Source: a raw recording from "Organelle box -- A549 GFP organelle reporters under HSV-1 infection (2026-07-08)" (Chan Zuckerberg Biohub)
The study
Live A549 human lung adenocarcinoma cells, each well carrying one GFP organelle marker, are left uninfected or given mCherry-tagged herpes simplex virus 1 (HSV-1) at MOI 3 and imaged by spinning-disk confocal. With this marker there are 32 infected fields (wells B4, C4) and 18 uninfected fields (A4, D4); fields of one well may overlap and are not independent replicates.

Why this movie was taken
It is one field of that collection, from an infected well, not chosen for what it shows. Four panels show the same field: top left, GFP-PEX3 (peroxisomes), a maximum projection that may not span the whole cell depth; top right, label-free phase reconstructed from brightfield, one plane; bottom left, the virus's mCherry, which fills infected cells, one plane; bottom right, Hoechst (DNA), one plane. There are 7 frames, at 0, 3, 6, 9, 12, 15 and 18 h after virus addition; 0.351 µm per pixel. Cells can move, divide or detach unseen between frames. Fluorescence has fixed contrast, gamma 0.7, and may saturate; bleaching, drift and focus are uncorrected.

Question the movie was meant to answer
Do peroxisome signal and distribution, cell shape, nuclei and viral mCherry change over 18 h after HSV-1 is added, and if so when and in which cells?

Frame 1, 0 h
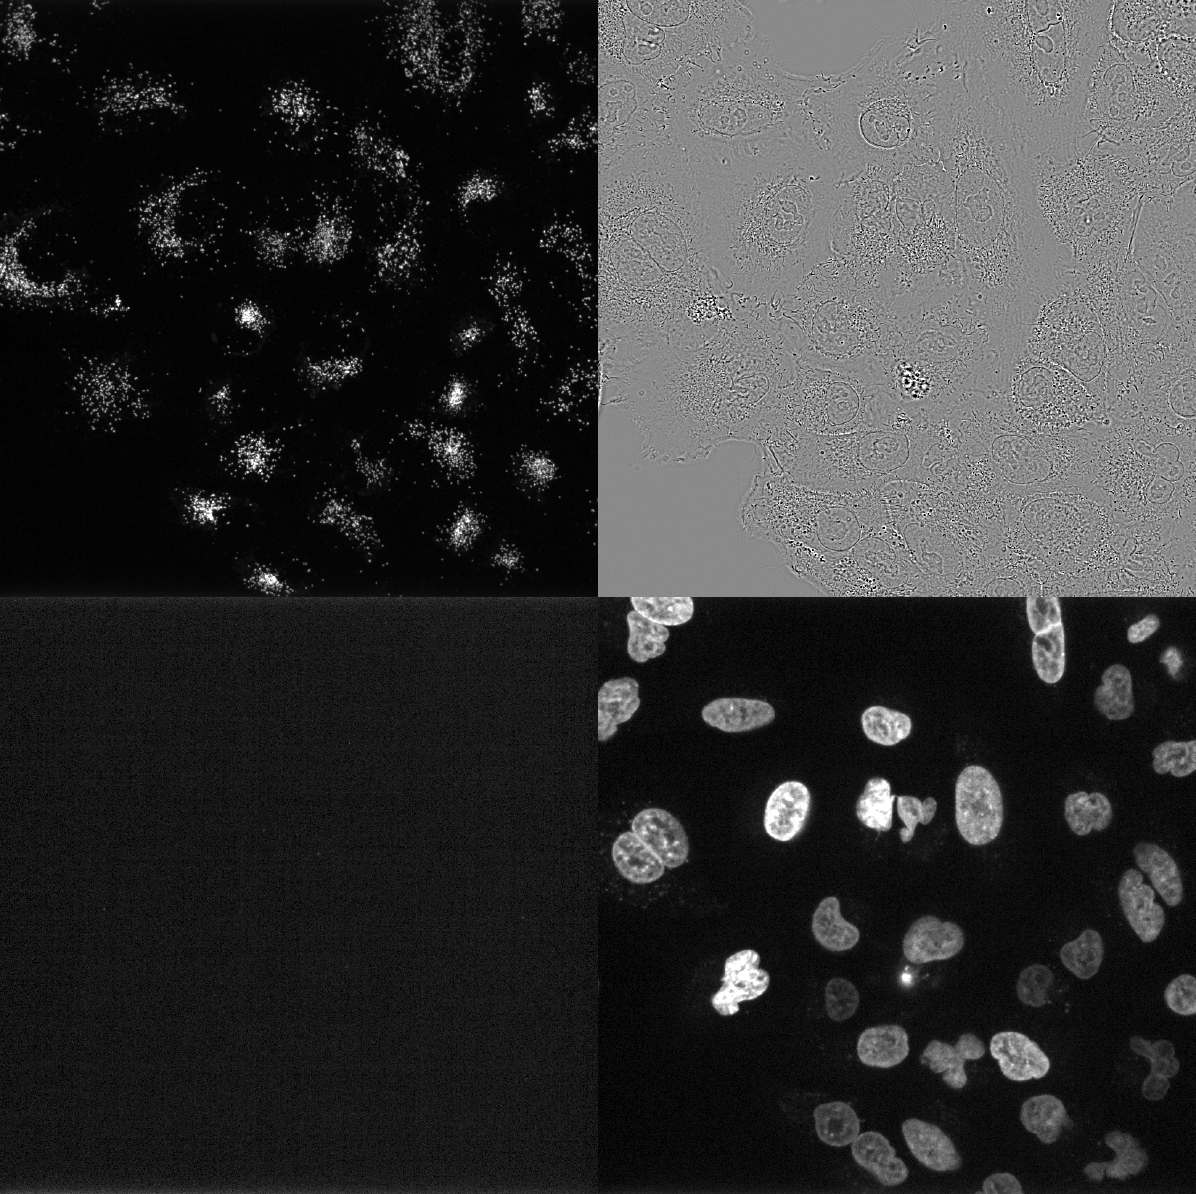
These A549 cells form a patchy epithelial sheet that is still intact and shows no viral gene product at 0 h. GFP-PEX3 sits in the membrane of peroxisomes, small organelles that oxidise very long-chain fatty acids, help make ether lipids and detoxify peroxide. In other work they also serve as platforms for antiviral MAVS signalling, and herpesviruses have been reported to alter their number. They move mostly along microtubules, so their placement also reports on cell architecture.

Here they are separate puncta, tightly gathered beside the nucleus in some cells and spread through the cytoplasm in others, with an arc of them wrapping one closely paired set of nuclei. That variety is the baseline against which any infection effect must be judged.

HSV-1 must enter, deliver its DNA to the nucleus and express genes before mCherry can accumulate, so the empty mCherry panel is expected and does not say which cells have taken up virus. Most cells are flat and spread, with visible nucleoli and textured chromatin. Many nuclei are already lobed or paired, probably reflecting the abnormal divisions of a cancer line, so odd nuclear shape alone will not signify infection. One granular, compact body with a condensed speck of DNA is probably a dying cell or its remains, present before infection could have caused it.

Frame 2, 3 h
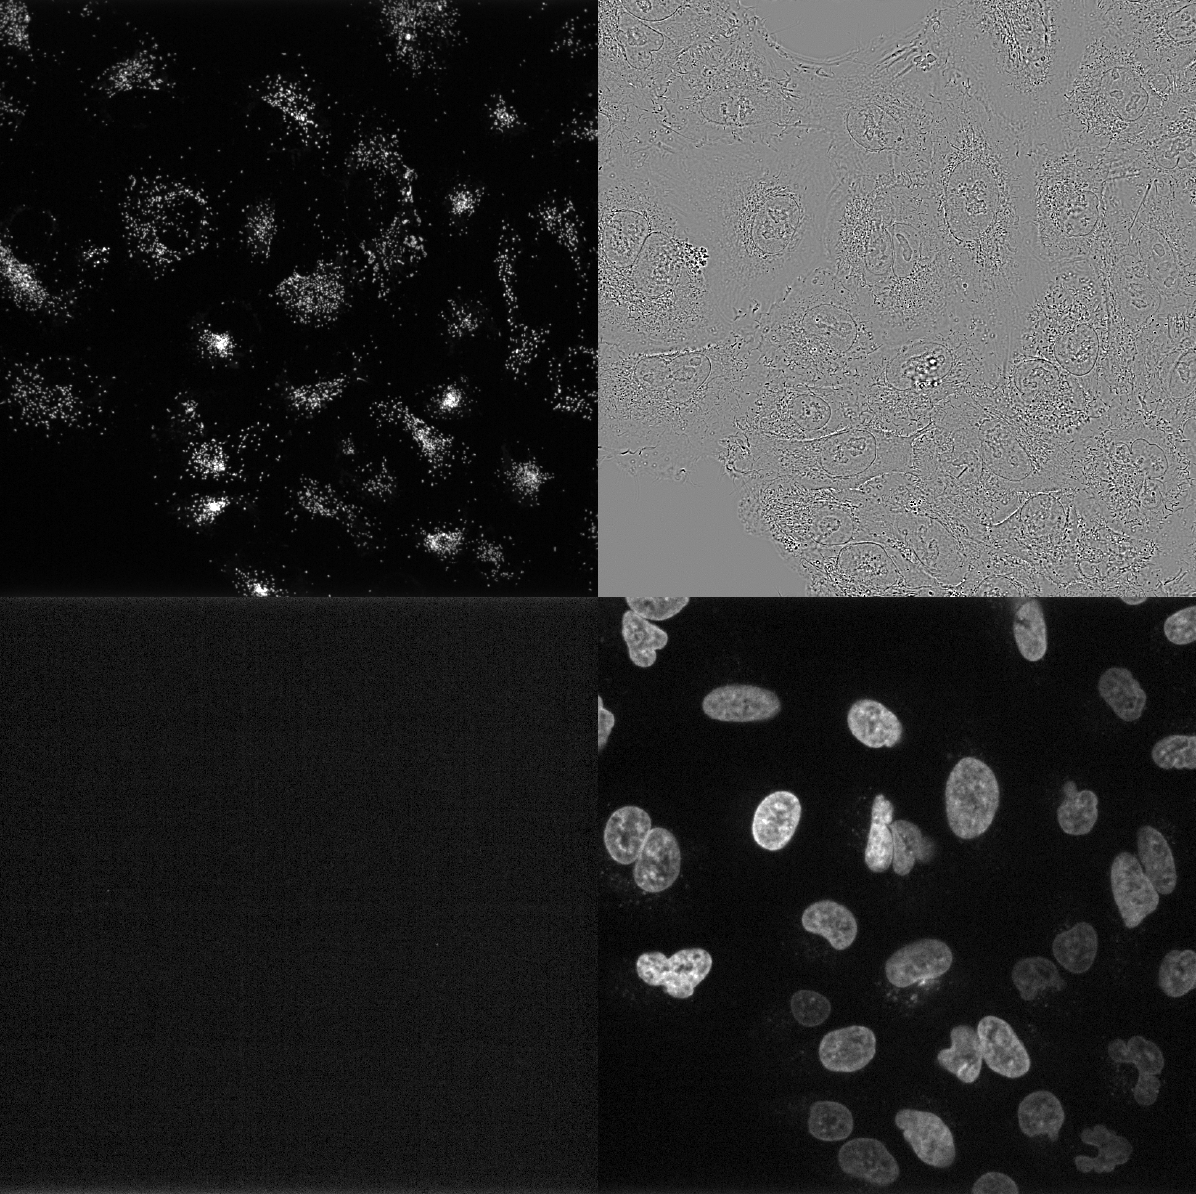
At 3 h the cells are behaving like a motile, healthy epithelium, and none shows detectable mCherry. HSV-1 immediate-early genes can be active by this time in other work, so early infection may be under way; the reporter cannot yet tell.

Peroxisomes are being repositioned as the cells move. In one cell the one-sided crescent has become a ring around its oval nucleus. The large paired nuclei have pivoted around each other, while their peroxisomes stay on the flank they already occupied and look more compact there. The cell with the bright lobed nucleus has migrated roughly 24 µm along the sheet, carrying its spread peroxisomes with it. Microtubule transport and cell movement probably explain this; no shared change suggests a viral effect.

Nuclei are on average about a tenth dimmer in Hoechst than at 0 h, and some look smoother. Uninfected nuclei dim by a similar amount over the same three hours, so this is not evidence of infection. The condensed DNA speck has become scattered grains against a neighbouring nucleus, where a vesicle cluster now lies, so that neighbour may be engulfing the remains.

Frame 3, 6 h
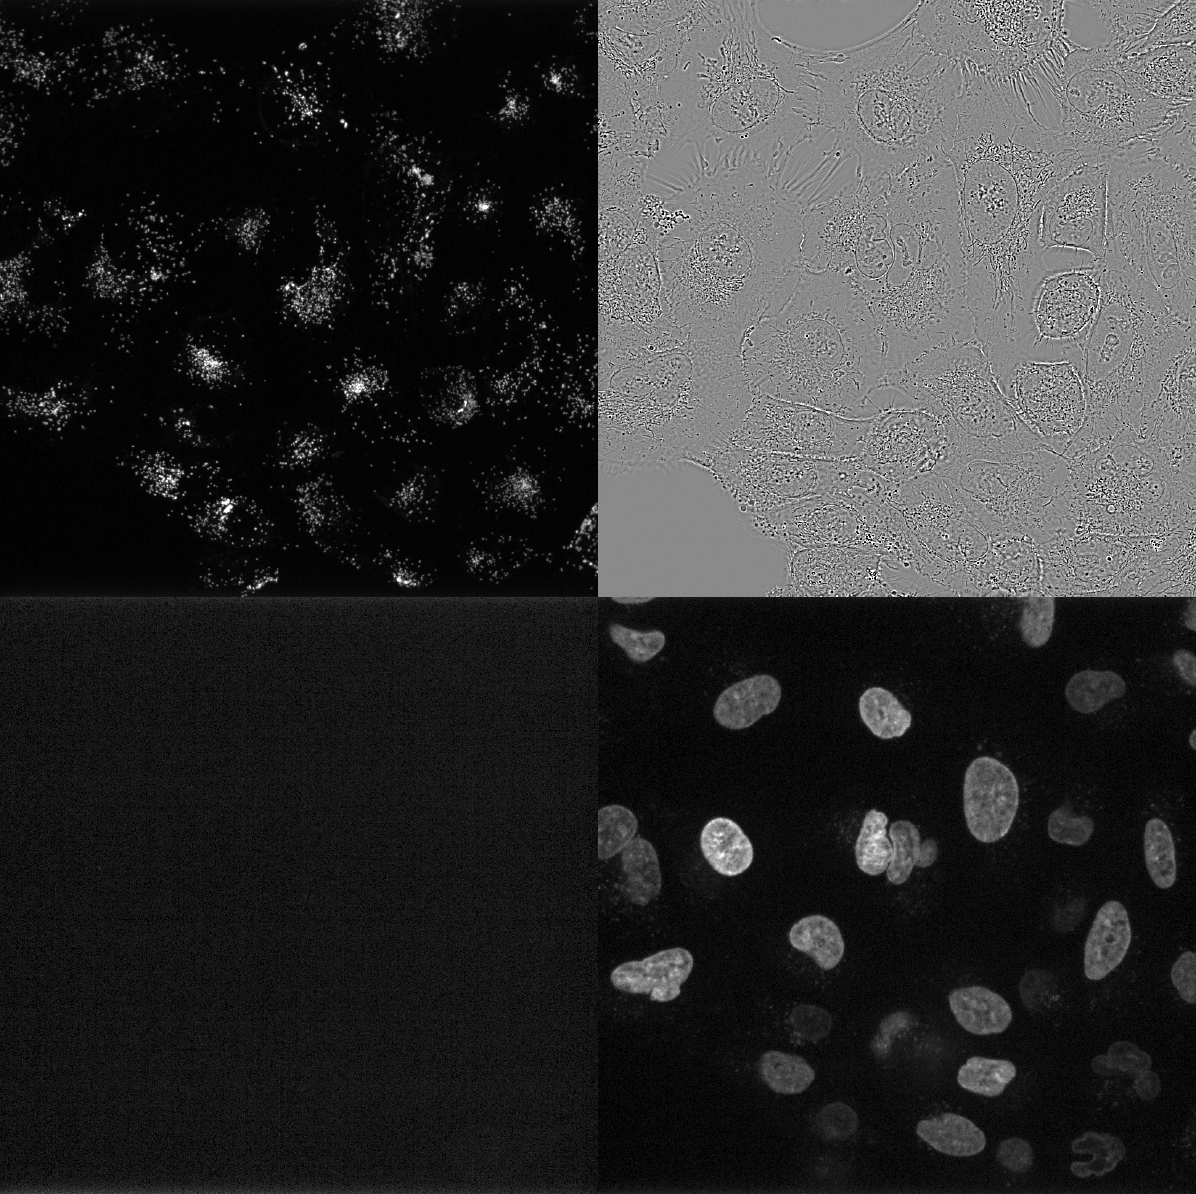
Some cells are now contracting and partly losing their grip. On one side of the sheet, neighbours that were flat at 3 h have drawn into compact bodies with thick refractile edges. Elsewhere, straight parallel fibres at cell margins suggest actin bundles under tension or retraction fibres still holding the substrate. No mitotic chromosomes are visible in the rounded cells, which argues against division, and uninfected fields at 6 h show no comparable group of contracting cells. An early infection effect is therefore likely, though these contracted cells have no detectable mCherry.

The first viral reporter is just emerging elsewhere. One still-flat cell with an indented nucleus carries a trace of mCherry barely above background, and its Hoechst now outlines the nuclear rim. That indented shape was already there at 0 h, so only the rim is new.

Nuclei in the rounded cells have become faint and blurred, probably because they rose out of the Hoechst plane, so dimming here need not mean DNA loss.

Peroxisomes remain discrete and show no shared response. The ring around the bright oval nucleus has opened into a one-sided cluster as that cell moved. The suspected engulfed remains can no longer be traced, leaving that idea unresolved.

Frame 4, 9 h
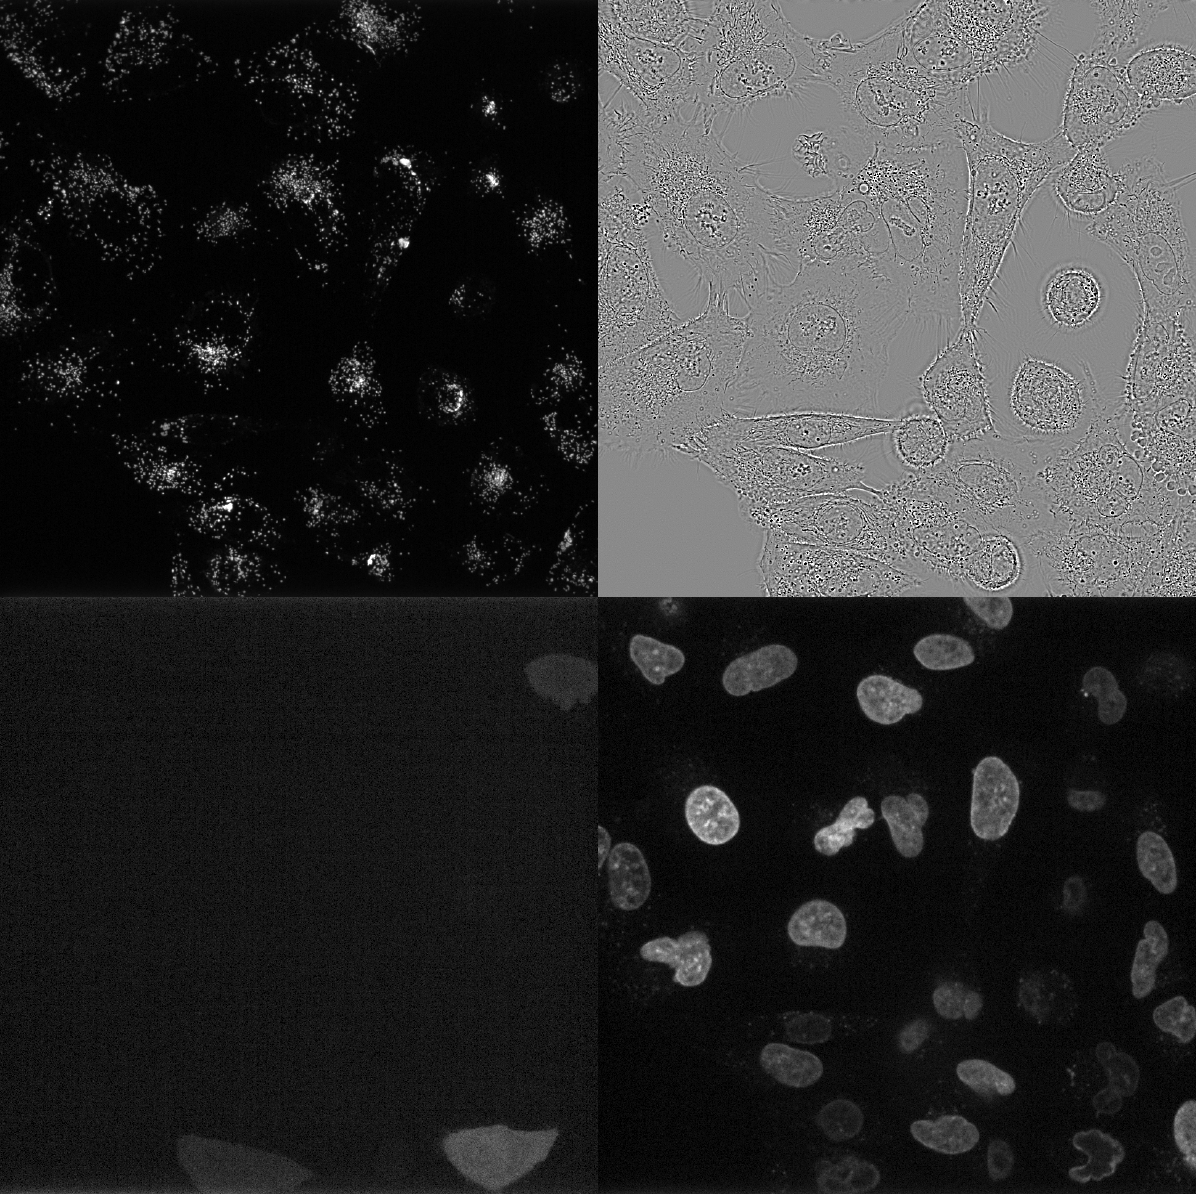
HSV-1 gene expression is now plain in a minority of cells: mCherry fills three of them to different levels, probably because infection advances asynchronously. Two remain flat and spread; the third is compact. Two fully rounded cells carry only a trace, and other rounded cells are still negative, including the one with a crescent of peroxisomes. Rounding and reporter level are therefore not tightly coupled, and rounding may come before detectable mCherry.

The brightest positive cell is the one that had a trace at 6 h. Its indented nucleus is dim with Hoechst concentrated at its rim, more sharply than at 6 h. Viral replication compartments push host chromatin outward in other work (PMC6832731). The indentation itself was present at 0 h, but the growing rim in a flat cell with rising reporter fits replication compartments better than focus alone.

The sheet is losing cohesion as cells retract, opening gaps and leaving narrow bridges, while uninfected sheets stay closed or fill their gaps. One large cell has narrowed into a spindle, with many peroxisomes gathered into two bright clumps; a rounded cell holds a bright crescent of them. Both lack detectable mCherry, whereas the flat positive cells keep discrete puncta, so this gathering probably follows cell contraction more than reporter level.

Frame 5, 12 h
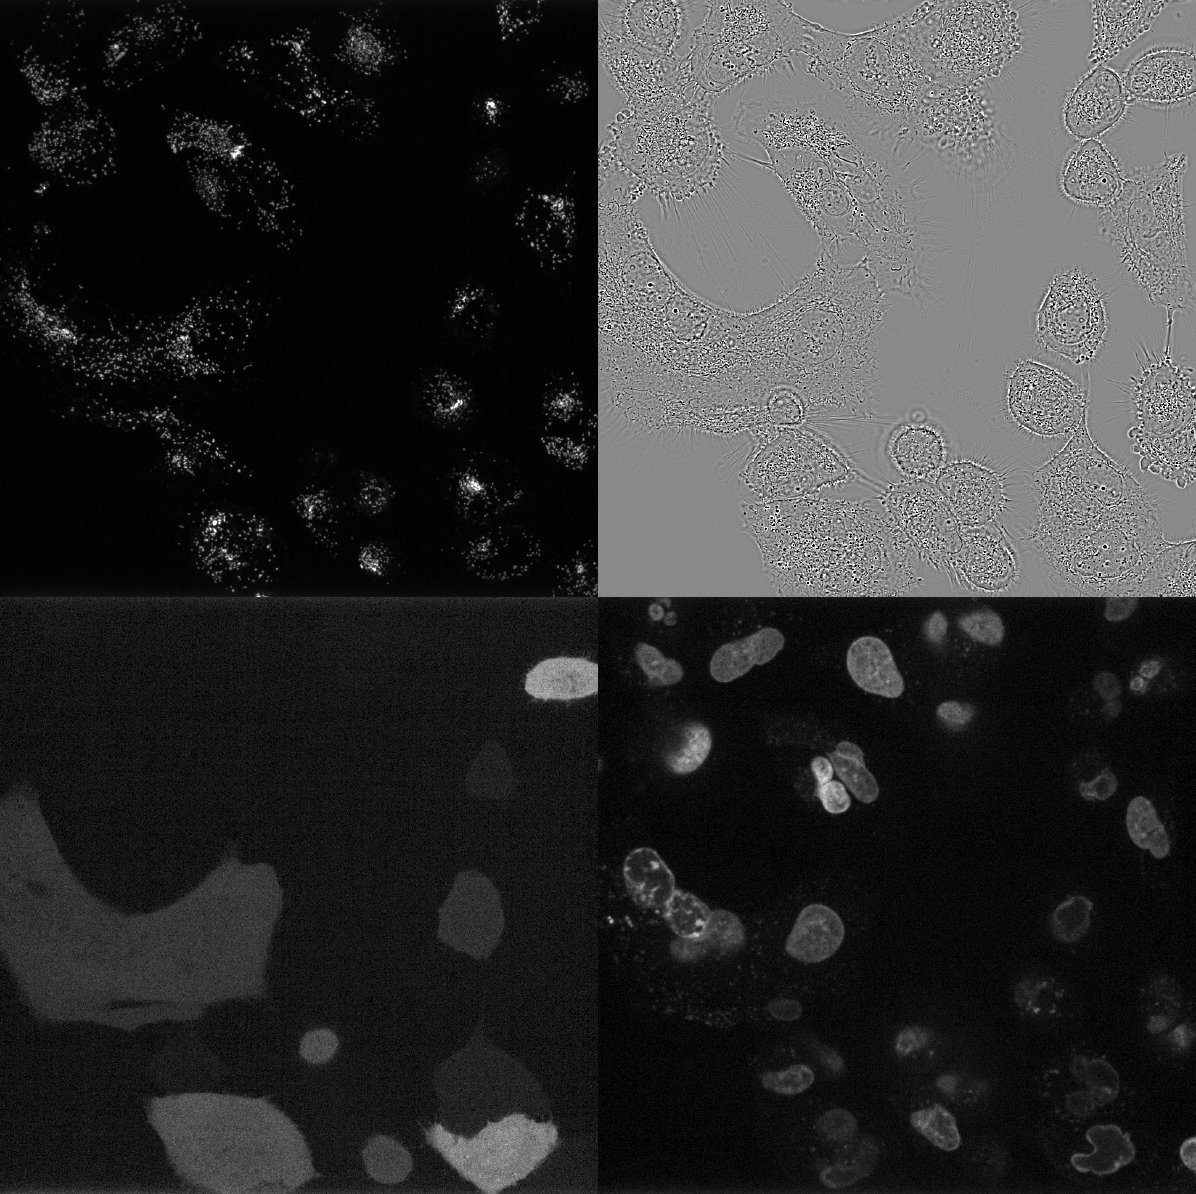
The infection is now widespread, and several cells have probably fused. One mCherry-filled mass, with even signal and no clear internal border, spans nuclei that belonged to separate negative cells at 9 h. Shared cytoplasm from virus-driven membrane fusion explains this best, though tightly apposed cells infected in step remain possible. Two adjacent nuclei, apparently the pair that lay side by side from the start, have chromatin pushed into a rim and coarse clumps around dark spaces, as expected if viral replication compartments are expanding. Another, contributed by a different cell, stays smooth, so nuclei sharing this cytoplasm need not be at the same stage.

Fusion is not general: the brightest flat cell keeps a sharp border with a faintly positive neighbour along their whole contact. Two rounded cells that had only a trace at 9 h and one that was negative are now clearly positive, supporting rounding before strong reporter; the peroxisome-crescent cell remains negative. In the compact early-positive cell, among the brightest, DNA now lies in two small condensed bodies, perhaps an early sign of death. Retraction has opened a large gap crossed by fine fibres, and the spindle cell has retracted or detached.

Peroxisomes in the mass form a continuous band along its concave edge but remain discrete, suggesting redistribution.

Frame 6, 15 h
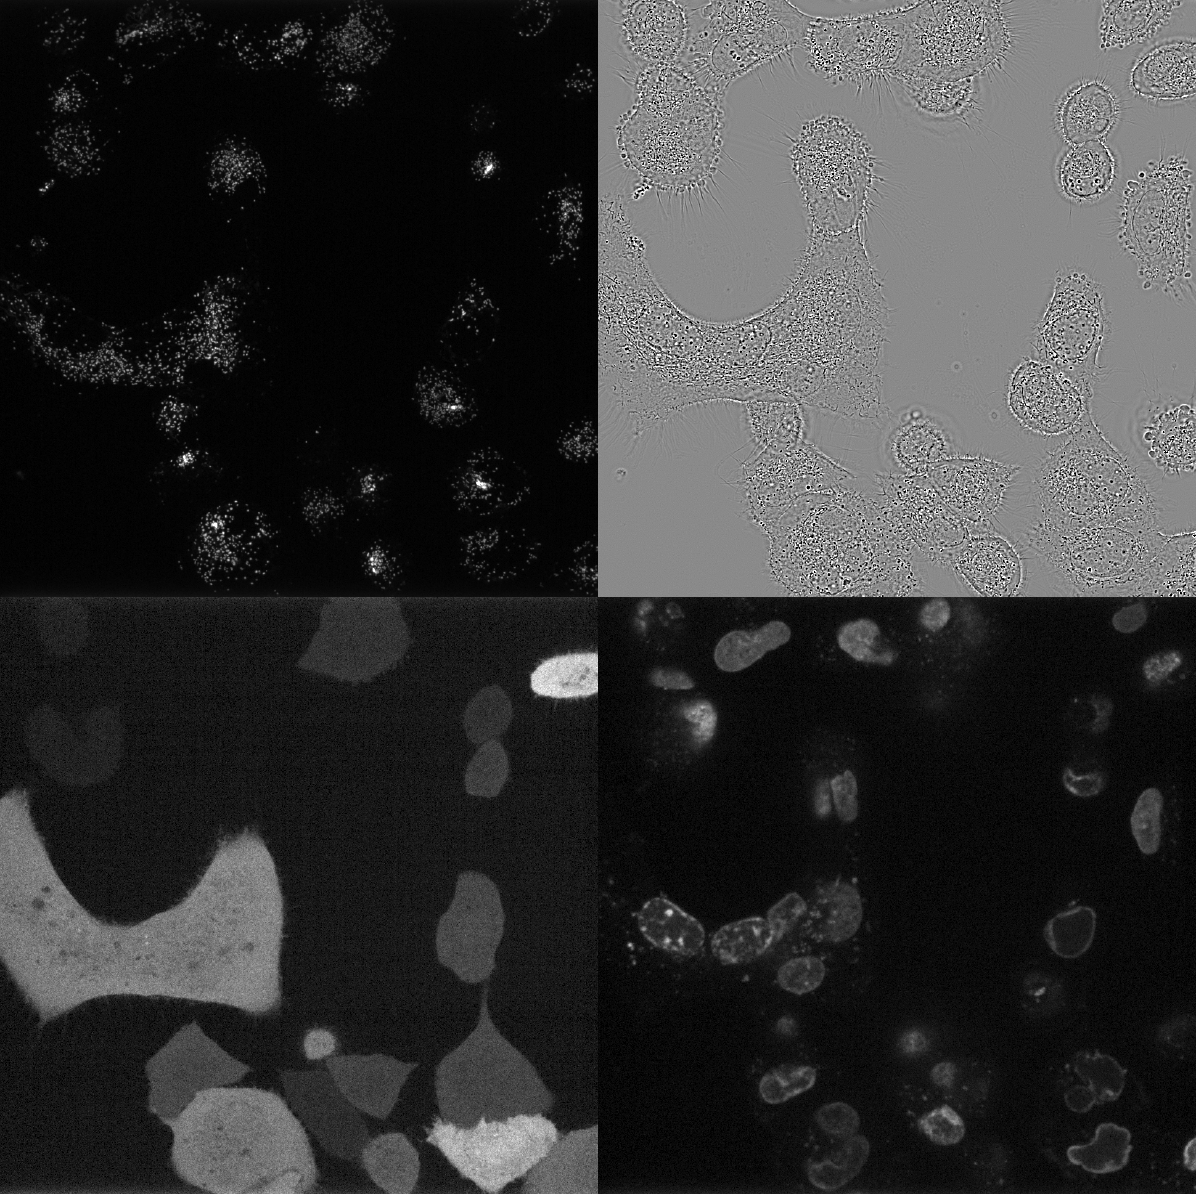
Viral gene expression is now rising in most cells, and the large mass behaves as one cytoplasm. Its mCherry has climbed about fourfold and nearly evenly from end to end, while its nuclei have drawn into a loose central cluster and its outer margin has pulled into a smooth arc between anchored corners. This strengthens the case for fusion, with a shared contractile cortex probably shaping the edge. Small pockets excluding mCherry are probably vacuoles. Its once-smooth nucleus probably now looks dimmer and grainier, perhaps catching up with its neighbours.

Newly clear positives include a broad spread cell at the sheet edge and, dimly, two cells nearby, one of which already cups a negative neighbour. A separate positive cell has a nearly hollow nucleus with a sharper chromatin rim, consistent with advancing replication compartments.

Two neighbours with lobed nuclei of unequal Hoechst brightness have contracted against the mass into what looks like one body, gathering their peroxisomes. It lacks mCherry, so contact with the mass has not produced detectable cytoplasmic mixing; whether those two fused or one overlies the other is unclear. The peroxisome-crescent cell also remains negative, and a compact bright DNA speck now sits in it, from condensing chromatin or taken-up debris.

Peroxisomes stay punctate even in strongly positive cells. Total GFP-PEX3 signal is under half its 0 h level but roughly steady in uninfected fields, so bleaching alone does not explain the fall.

